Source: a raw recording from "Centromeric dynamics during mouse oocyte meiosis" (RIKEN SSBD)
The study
Confocal time-lapses of mouse oocytes in meiosis, covering SUMO, PIAS ligases, Sgo2 and PP2A at centromeres, and centromeric cohesion.

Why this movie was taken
It is one of several recordings of a two-tag fusion placed at kinetochores through CENP-C. Here the oocyte expresses mEGFP-Rec8f(nc)-mCherry-CENP-C, whose Rec8 fragment (part of a meiotic cohesin subunit) is, by its name, non-cleavable; "mut" in the file name agrees. A companion set carries a cleavable fragment. By design, a cut between the tags should separate mEGFP from the CENP-C-anchored mCherry. Left: fluorescence, maximum projection of 5 planes 3.9 µm apart, green mEGFP and magenta mCherry (probable; the archive's colour key seems copied from another set). Right: transmitted light, middle plane only. Field 35 µm, 0.138 µm per pixel; 193 frames about 2 min apart, 0 to 383.1 min. The meiotic stage at the first frame is not recorded. Whole-field jumps are probably re-centring. Images are smoothed, gamma 0.8, with fixed contrast per channel for this movie alone; bleaching is uncorrected, and a weak channel may show mostly background. Wide plane spacing can miss spots.
Question the movie was meant to answer (inferred): how do the two tags at kinetochores behave over time when the Rec8 fragment between them is non-cleavable?

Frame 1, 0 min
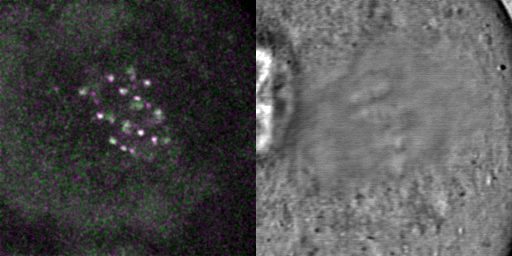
This mouse oocyte is in an M-phase of meiosis, most likely late prometaphase or metaphase I, though the stage is not recorded. It has no nuclear outline, and its spindle shows in transmitted light as a smooth zone that excludes the granular organelles. Chromosomes form a rough, slightly tilted band of texture across that zone, with about twenty resolved kinetochore spots scattered over roughly 12 µm. That spread is broader than a single tight plate would give, and would fit bivalents whose homologous kinetochores are pulled toward opposite poles. A mouse bivalent set would carry 40 sister-kinetochore pairs, so some are probably merged or missed between planes.

In normal meiosis I, separase cuts Rec8 along the chromosome arms, letting homologs part, while Sgo2-PP2A protects centromeric Rec8. In mouse oocytes that protection belongs to meiosis I and is no longer robust during metaphase II arrest (PMC12436617). The probe places a Rec8 fragment between mEGFP and CENP-C, so a cut should release mEGFP while mCherry stays at the kinetochore. This fragment should resist cutting and serve as the control for other causes of mEGFP loss.

Most kinetochores now carry both tags, as expected for an intact fusion. The balance varies from spot to spot, probably from noise, focus or slight offsets between channels. Endogenous Rec8 is not labelled, so chromosome separation will have to report its cleavage.

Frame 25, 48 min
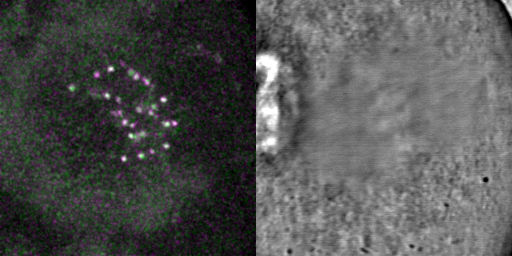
The bivalents appear to be held under tension from both poles, and the oocyte is still waiting before anaphase. From about 32 min the kinetochores sort more clearly into two ragged, tilted rows about 5 µm apart, flanking the chromosome band. This supports the earlier reading of homologous kinetochores pulled toward opposite poles while chromosome arms stay joined, and favours metaphase I. The rows blur and re-form without steadily parting, so arm cohesion has probably not been cut; jostling and spindle rotation could produce the same changes.

Alignment may be incomplete. From about 10 min a kinetochore repeatedly lies poleward of its row, and faint double-tagged spots come and go beyond the opposite side of the plate. These could be an unaligned chromosome partly out of focus, or a probe aggregate. Poorly attached chromosomes can restrain APC/C through the spindle checkpoint, but checkpoint activity is not measured here.

Kinetochores keep both mEGFP and mCherry, as expected of an uncut fusion. With separase probably still inactive, that does not yet test the fragment's resistance.

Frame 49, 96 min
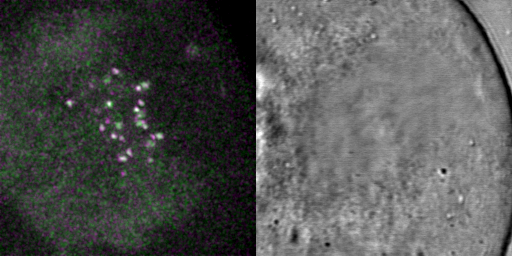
The oocyte is still holding its bivalents in metaphase I, with no sign of anaphase. The two kinetochore rows become crowded around 72–80 min, then separate clearly again by 88 min, still only about 4–5 µm apart. The tilted plate now stands somewhat more upright. Continued separation without progressive parting fits homologs pulled apart by the spindle while arm cohesin holds them.

The spindle does not measurably migrate in this interval. The plate stays about 15–16 µm from the refractile body beyond one pole, and its distance to the nearer cortex shortens by only about 1 µm on average, within its frame-to-frame jitter. Actin-driven migration toward the cortex is typical of mouse meiosis I, but here it is either already over, very slow, or directed along the viewing axis.

The poleward kinetochore is fainter or indistinct at 72–80 min but prominent again at 96 min, so alignment may remain incomplete. The faint signal toward the nearby cortex persists as a fuzzy, changing patch, leaving an out-of-focus chromosome or aggregate possible.

Kinetochores retain both tags, but this still precedes the separase test.

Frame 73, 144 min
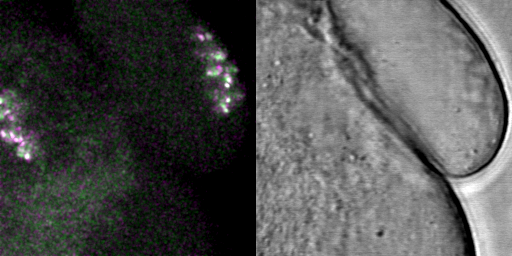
The oocyte has cut its arm cohesion and gone through anaphase I and polar body formation within this interval. Homologous kinetochores are still only about 5 µm apart at 120 min, begin to part by 124 min, and form two sets about 18 µm apart by 128 min and 30 µm apart by 144 min. This abrupt, whole-set parting implies that APC/C released separase, which cut endogenous Rec8 along the arms. As the sets part, the plate swings by roughly 45°, through turning of the spindle or of the oocyte.

Alignment was incomplete until shortly before. The outlying poleward kinetochore is lost to view at 112–114 min but stands out again at 116–118 min, and the faint patch near the cortex persists to 122 min. The meiosis I checkpoint responds weakly to a few misaligned chromosomes (PMC3898714), so anaphase may not have waited for full alignment.

A furrow dents the cortex at 130 min and by 134 min separates a large, organelle-poor polar body with one chromosome set. Its size might mean the spindle midzone lay deep, from a central spindle or weak spindle migration after anaphase onset (PMC6168559).

Both sets keep mEGFP with mCherry at close to their earlier balance. In two companion oocytes with the cleavable fragment, kinetochores lose more than half of their relative mEGFP within about 10–15 min of parting. Separase can therefore act at this site despite any Sgo2-PP2A, so the fragment's survival here most likely reflects its mutation.

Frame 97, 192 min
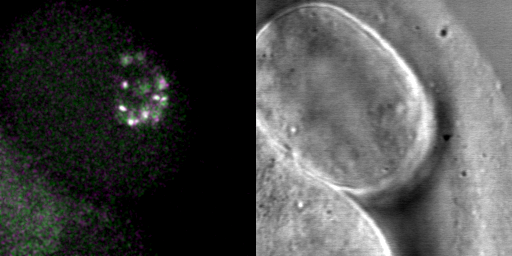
The oocyte has finished meiosis I, and this interval follows only the chromosomes in the polar body; the set kept by the oocyte leaves the field at about 148 min, so its progress toward metaphase II cannot be judged here.

The polar body chromosomes keep their kinetochores near the outer cortex but rearrange. A flattened arc at 144 min becomes a curved cluster by 160–168 min, then a rounder, partly hollow group about 10 by 7 µm by 192 min. Probably the array is tilting and compacting as the anaphase spindle loses its hold; a changed viewing angle after refocusing could contribute. Discrete spots persist, and no second, ordered segregation is visible.

Kinetochores still carry both mEGFP and mCherry about an hour after anaphase began, with no selective mEGFP loss. The earlier part of this interval is the more telling, because in companion oocytes with the cleavable fragment mEGFP is low for about 40 min after anaphase and then starts to return, probably as uncut probe loads. By 192 min, persistence alone would no longer distinguish an uncut fusion from a refilled one.

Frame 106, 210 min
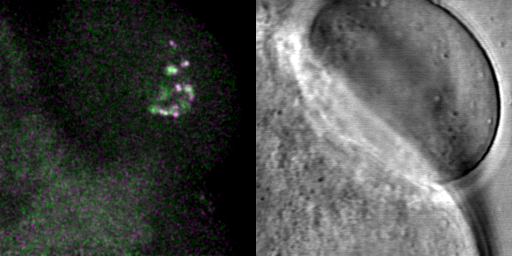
The polar body chromosomes hold a loose, hollow cluster with no ordered second division, but they begin to leave the outer cortex. From 192 to 208 min the cluster stays about 10 by 7 µm, so the compaction suggested earlier has not continued. Its outer edge lies only 1–2 µm from the polar body membrane until about 200 min, and about 5–6 µm from it by 208–210 min. Loss of spindle or cortical anchorage could explain this, but the polar body is also tilting through the focus, which could open the same gap in projection. The shorter ring with a few trailing spots at 210 min coincides with a large focus shift, so it may be another optical slice rather than a new arrangement. No clear nucleus surrounds the kinetochores, and discrete CENP-C-anchored spots persist, but chromosome condensation cannot be judged.

Kinetochores still carry both tags. By 208–210 min some spots are richer in mEGFP and others in mCherry, with small displacements between the two. This probably reflects motion or focus differences between channels; cutting should instead lower mEGFP selectively across the set.

The oocyte cytoplasm shows more diffuse signal than the polar body, perhaps unbound probe or autofluorescence. Its own chromosome set is still not clearly visible, so metaphase II progress remains untested.

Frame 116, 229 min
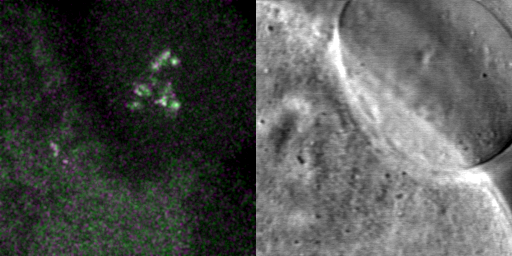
The polar body chromosomes remain a loose group, and the first probable kinetochores of the oocyte's own set come into view. By 229 min, two or three small spots lie in the oocyte cytoplasm roughly 17 µm from the polar body cluster. They may belong to chromosomes retained after anaphase I, perhaps only entering the imaged planes now; too few are visible to judge a metaphase II plate.

Within the polar body, kinetochores pass from a ring with trailing spots (213–215 min) to an open arc (219–223 min), then to separated clumps. They continue to retreat from the outer cortex, from about 6–7 µm at 213–217 min to 10 µm or more by 221–225 min, and come to lie nearer the oocyte. Lost anchorage could explain this drift, but so could polar body tilting, since focus is shifting too. No two ordered sets part, so sister segregation is not evident.

Polar body kinetochores still carry mEGFP with mCherry. The oocyte spots look relatively mCherry-rich, but are too faint and too few to imply cutting.

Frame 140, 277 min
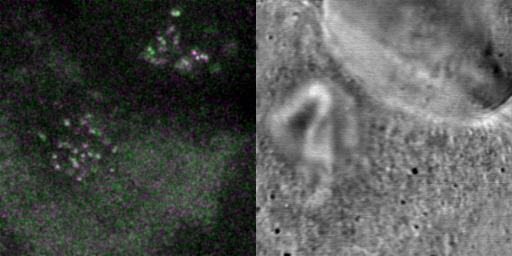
The oocyte's own chromosomes are now in view, condensed enough to show discrete kinetochores and probably in prometaphase or metaphase II. Kinetochores appear across the oocyte cytoplasm by 253 min, and by 277 min about 25 occupy roughly 10 by 9 µm. They probably entered the imaged depth as focus shifted, rather than having just assembled. More than 20 spots would fit some sister kinetochores being resolved separately, but noise makes the count uncertain. They form no clear paired rows, so chromosomes may be unaligned, or a metaphase II plate may be seen obliquely. The group partly overlaps a smooth, organelle-poor zone, possibly the spindle, although a surface fold could look similar.

The polar body kinetochores loosen into a straggling group with outliers, without parting into two sets. Weak spindle organisation could explain this scatter.

Both tags are present at kinetochores in both cells, and the mCherry-rich look of the first few oocyte spots does not hold across the set. This late, it says little about cutting: kinetochores of companion oocytes with the cleavable fragment also carry both tags again by about two hours after anaphase, probably from newly loaded probe.

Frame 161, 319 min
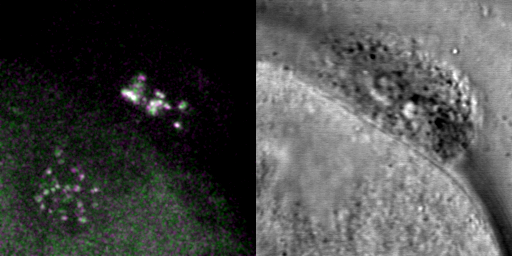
The polar body is probably dying, while the oocyte beside it looks intact. From about 287 min its kinetochores brighten and draw into clumps while the cell is still rounded and keeps its faint diffuse signal. By 295 min that diffuse signal has dropped to near black although the cell is still rounded, now with coarse granules; by 297 min it has collapsed into a flattened, granular body. That order suggests chromatin compaction first, then membrane failure with leakage of soluble contents, then collapse. Osmotic or light stress could contribute, and the cause is not shown. Flattening may also bring more kinetochores into the imaged planes, although the brightening begins before the collapse. The earlier scatter of these kinetochores may have been early deterioration.

The oocyte keeps about 20–25 discrete kinetochores over roughly 10 by 8 µm, now within a clearer organelle-poor zone, strengthening the spindle reading. They do not part into two sets, consistent with prometaphase or metaphase II.

Both tags brighten together in the polar body and persist in the oocyte. Signal after collapse no longer tests cleavage in a living cell.

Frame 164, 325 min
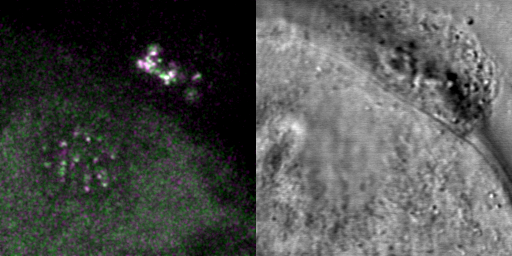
The polar body now behaves like an inert remnant, while the oocyte still moves its chromosomes, which strengthens the reading that only the polar body has died. Focus alternates between two depths here, so matching depths must be compared. Across 4 minutes, the polar body's granules and its clumped kinetochores, including two outliers, return in nearly the same arrangement. The oocyte kinetochores do not: a scattered group with several central spots at 319 min becomes a more open ring at 323 min, although a slight depth mismatch could contribute.

About 20 oocyte kinetochores still occupy roughly 9 by 8 µm within the organelle-poor zone. Their intermittent ring could be a metaphase II plate seen along the spindle axis or a prometaphase arrangement around the spindle, with microtubule forces probably jostling the chromosomes. No two sets separate, so anaphase II is not evident.

Oocyte kinetochores keep both tags despite noisy spot-to-spot balance. Without anaphase II, this adds no new cleavage test.

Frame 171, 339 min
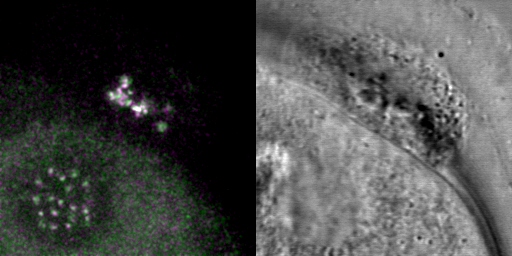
The oocyte is most likely holding its chromosomes on a metaphase II plate viewed almost along the spindle axis. From 329 min onward about 20 kinetochores occupy a rounded, fairly evenly spaced disc, with spots inside as well as around its rim. By 339 min it spans about 7 by 8 µm, perhaps slightly tighter than before, though changing focus could account for that. Twenty would match the expected number of chromosomes if each sister kinetochore pair overlaps along the line of sight. A surrounding zone of weaker diffuse signal fits a spindle region that excludes cytoplasmic material.

This view weakens the earlier case against anaphase II, because sisters parting along the line of sight could still overlap in projection. Metaphase II arrest, normally maintained by Emi2 restraining APC/C, remains the simpler explanation.

Oocyte kinetochores keep both tags, without selective mEGFP loss. The dead polar body's granules and clumped kinetochores still return unchanged at matching depths.

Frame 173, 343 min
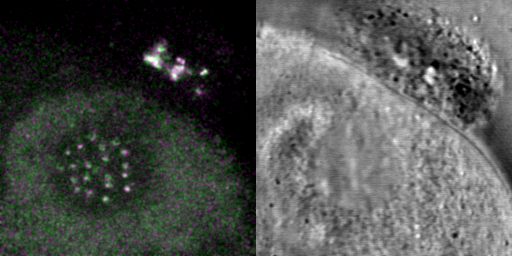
The oocyte keeps its chromosomes in the same probable metaphase II disc, with no anaphase II evident. About 20 kinetochores remain spread across the disc and around its rim. They span roughly 9 by 8.5 µm by 341–343 min, so the slight tightening suggested at 339 min was not sustained. Small rearrangements could reflect spindle forces or the changing focus, which shifts again at 343 min.

The whole disc now lies within a more complete zone of weak diffuse signal, overlapping the smooth, organelle-poor region in transmitted light. This supports a spindle seen nearly end-on, with its microtubules and chromosomes excluding organelles and perhaps some unbound probe. Sisters separating along the line of sight would still be hard to detect.

Oocyte kinetochores retain both tags, with no selective mEGFP loss. The dead polar body keeps its two main kinetochore clumps and two outliers; the outliers' exchange in brightness probably reflects focus rather than movement.

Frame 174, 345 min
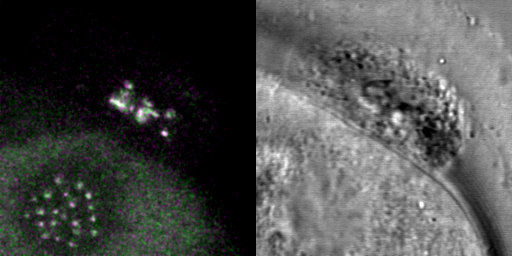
The oocyte holds its probable metaphase II plate almost unchanged over these two minutes. Its chromosomes shift together with the polar body, so the large displacement is re-centring of the field, not spindle migration. Once that is allowed for, most of the roughly 20 kinetochores can be matched to their earlier neighbours within the same disc, about 9 by 9 µm. This fits chromosomes held in balance by spindle microtubules, and suggests that some of the earlier apparent rearrangement came from focus rather than true jostling. The weak-signal zone still surrounds the disc, and no second set appears, so arrest before anaphase II remains likely, although separation along the line of sight could be missed.

The dead polar body keeps its two kinetochore clumps, while its two outliers swap brightness again, which supports a focus effect.

Oocyte kinetochores keep mEGFP with mCherry. Without anaphase II, this is not a new test of cleavage.

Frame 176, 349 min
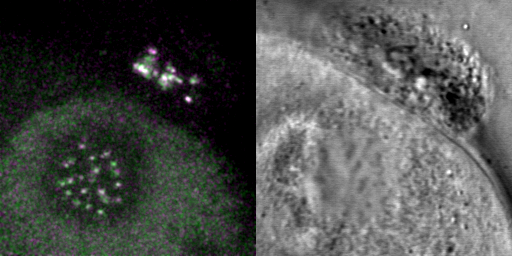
The oocyte holds its chromosomes in the same probable metaphase II disc, with no second set emerging. The disc and the dead polar body shift together by nearly the same amount, so this is again re-centring rather than spindle migration. With that removed, many of the roughly 20 kinetochores match their earlier neighbours. Those on the side away from the nearby cortex appear to sit about 1 µm further inward, narrowing the disc to about 8 by 9 µm. A faint outer spot dropping out could explain that as well as movement.

A few kinetochores now lie in close pairs under 1–1.5 µm apart. A slight spindle tilt might be starting to resolve sisters, but neighbouring chromosomes or noise are equally plausible.

The weak-signal zone is now fully in view, about 13 µm across, and encloses the disc on all sides. It broadly coincides with the organelle-poor zone, which granular cytoplasm borders, supporting a spindle region seen nearly end-on.

Kinetochores keep both mEGFP and mCherry, without a new separase test.

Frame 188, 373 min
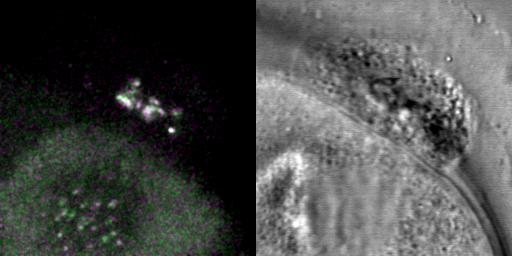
The oocyte still holds its chromosomes in one probable metaphase II group, but that group has probably drifted within the cell. The dead polar body looks nearly identical at 349 and 373 min, so it serves as a landmark at similar depths. Measured against it, the kinetochores move about 2 µm, roughly parallel to the cortex, in the same direction throughout. The organelle-poor zone appears to shift with them, so the whole spindle may be sliding or turning, perhaps through cortical actin forces. Rotation of the oocyte beneath its polar body could look the same.

About 20 kinetochores remain spread over roughly 9 by 8 µm, and no second set emerges. By 373 min their order is less even, some lie in short oblique rows, and the zone's mottled texture has become streaky. A tilting spindle is possible, but the dimmer spots and shifting focus make this uncertain.

Oocyte kinetochores keep both tags. Small mEGFP-mCherry offsets probably reflect movement between channels, and without visible anaphase II there is no new separase test.

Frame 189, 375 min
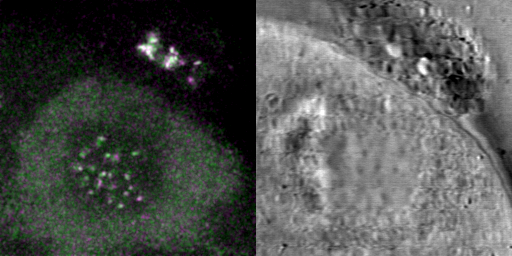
The oocyte holds its probable metaphase II plate essentially unchanged, and no anaphase II is evident. Its kinetochores and the dead polar body's clumps shift together by about 7–8 µm, so this is re-centring of the field rather than spindle migration. Any leftover movement between them is within about a micrometre, no more than focus can produce, and the slow drift seen by 373 min, about 0.1 µm per minute, is too slow to be judged over these two minutes.

The whole disc is now in view, with roughly 20 kinetochores spread over about 9 by 9 µm inside a complete zone of weak diffuse signal. The organelle-poor zone that overlaps it has lost its streaks and looks finely mottled again as focus changes, which weakens the earlier suggestion of a tilting spindle. Sisters parting along the line of sight could still be missed.

Oocyte kinetochores keep mEGFP with mCherry. One polar body outlier turns dimmer and mCherry-rich, but in dead material and with shifting focus this is not evidence of cleavage.

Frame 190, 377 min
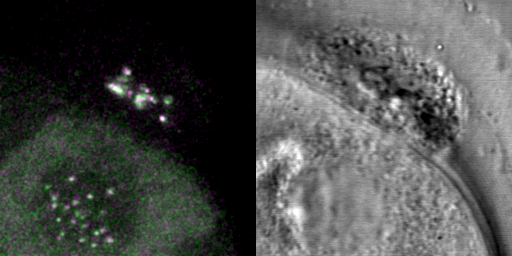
The oocyte keeps its probable metaphase II plate, with no visible change in chromosome organisation over these two minutes. Its kinetochores and the dead polar body's clumps shift together by nearly 7 µm, so the field was re-centred again. After allowing for that, several kinetochores on the rim and lower side of the disc match their earlier neighbours to within about half a micrometre. About 20 still span roughly 9 by 9 µm, and no second set emerges, as expected of arrest before anaphase II, though sisters parting along the line of sight could be missed.

Streaks reappear in the organelle-poor zone as focus shifts. They could be spindle fibres or nearby membrane at that depth, but their coming and going does not support a progressive spindle tilt.

Oocyte kinetochores keep both tags. The polar body outlier that looked dim and mCherry-rich at 375 min is bright in both tags again, which supports a focus effect and rules against permanent mEGFP loss there.

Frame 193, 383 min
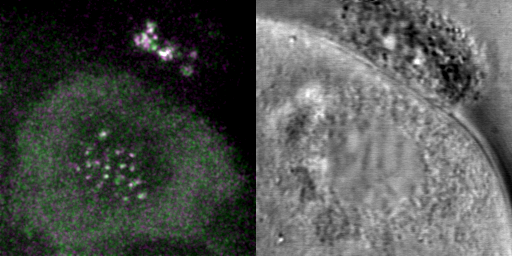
The oocyte ends the movie with its chromosomes still in one probable metaphase II group, more than four hours after anaphase I began. About 20 kinetochores span roughly 9 by 9 µm. Landmark spots on opposite sides of the group keep their spacing across the final re-centring, so it moves as a unit. It ends about 1 µm farther along the cortex relative to the dead polar body, in the same direction as before, bringing the slow drift since about 330 min to roughly 5 µm. The spindle may be sliding or the oocyte rotating beneath the polar body; the final focus change adds uncertainty to the last step.

The organelle-poor zone is crossed by nearly parallel streaks. If these are spindle fibres, they sit awkwardly with a strictly end-on view, so the spindle's orientation remains unsettled.

No second set emerges, consistent with Emi2-maintained arrest, although sisters parting along the line of sight could be missed. Kinetochores still carry mEGFP and mCherry, but so do those of cleavable-fragment oocytes once mEGFP has returned in meiosis II, so this is no test. Anaphase I remains the movie's one visible separase test: the fragment stayed uncut there, where the cleavable companion is cut.

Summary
Meiosis I parts homologous chromosomes when separase cuts Rec8 along their arms, while Sgo2-PP2A normally protects centromeric Rec8. From 0 to 120 min this oocyte held its bivalents in probable metaphase I, with homologous kinetochores in two ragged rows about 4–5 µm apart and no measurable spindle migration between 48 and 96 min. An outlying kinetochore was still poleward of its row at 116–118 min. Homologs began to part by 124 min and lay about 18 µm apart by 128 min, implying that separase had cut arm cohesin; a furrow appeared at 130 min and had separated a large polar body by 134 min.

The oocyte's set was then out of view from about 148 min until probable first spots at 229 min, so its entry into meiosis II was missed. Polar body kinetochores left the outer cortex from about 203–208 min, clumped from about 287 min, and the cell lost its diffuse signal by 295 min and collapsed by 297 min, probably dying. From about 329 to 383 min, roughly 20 oocyte kinetochores held one disc within an organelle-poor zone while drifting about 5 µm along the cortex relative to the dead polar body. This fits metaphase II arrest, although spindle orientation is unsettled and no anaphase II was seen.

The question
Largely answered for meiosis I. The two tags stay together: the mEGFP-to-mCherry balance at kinetochores is about the same before anaphase I (0–120 min), through it (124–146 min), and in the living polar body (to 192 min). In two companion oocytes with the cleavable fragment, the same measure falls by more than half within about 10–15 min of homolog parting while mCherry stays. A second non-cleavable oocyte went through anaphase I without such a fall. Separase therefore reaches this site and cuts the normal fragment despite any Sgo2-PP2A, so the survival here most likely reflects the mutation.

Limits remain. These are few oocytes, the balance is noisy, and a modest loss could be missed. In cleavable oocytes mEGFP returns within one to two hours, probably on newly loaded probe, so the double-tagged kinetochores seen at metaphase II (325–383 min) are not further evidence. Anaphase II was not tested.

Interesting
1. An outlying kinetochore was still poleward at 116–118 min, and a faint patch near the cortex persisted to 122 min, yet homologs were parting by 124 min. Anaphase may have begun with alignment only just complete, or incomplete, as a checkpoint that responds weakly to a few misaligned chromosomes would allow (PMC3898714). Confidence is low, since this is one cell and the patch may be an aggregate. Test with denser z-sampling, Mad2 imaging, and a count of chromosomes in each set after anaphase.

2. The polar body was large, roughly 28 by 21 µm at 208 min. A cleavable-fragment oocyte also made a large one, so the fragment's mutation is unlikely to be the cause. A deep spindle midzone, or weak spindle migration after anaphase onset, could produce it; enlarged polar bodies also occurred in 14% of control oocytes in another study (PMC6168559). I am fairly sure of the size but unsure of the cause. Measure cell volumes and midzone-to-cortex distance, and compare uninjected oocytes and those with perturbed actin.

3. Polar body kinetochores brightened and clumped from about 287 min, the diffuse signal vanished between 293 and 295 min while the cell was still rounded, and collapse followed by 297 min, yet both tags persisted at the clumps. This suggests chromatin compaction, then membrane failure, then collapse, with the bound fusion surviving. I am fairly confident of the order, not of the death pathway. Test with a DNA dye, a membrane-integrity dye and a caspase reporter, with reduced-light controls.

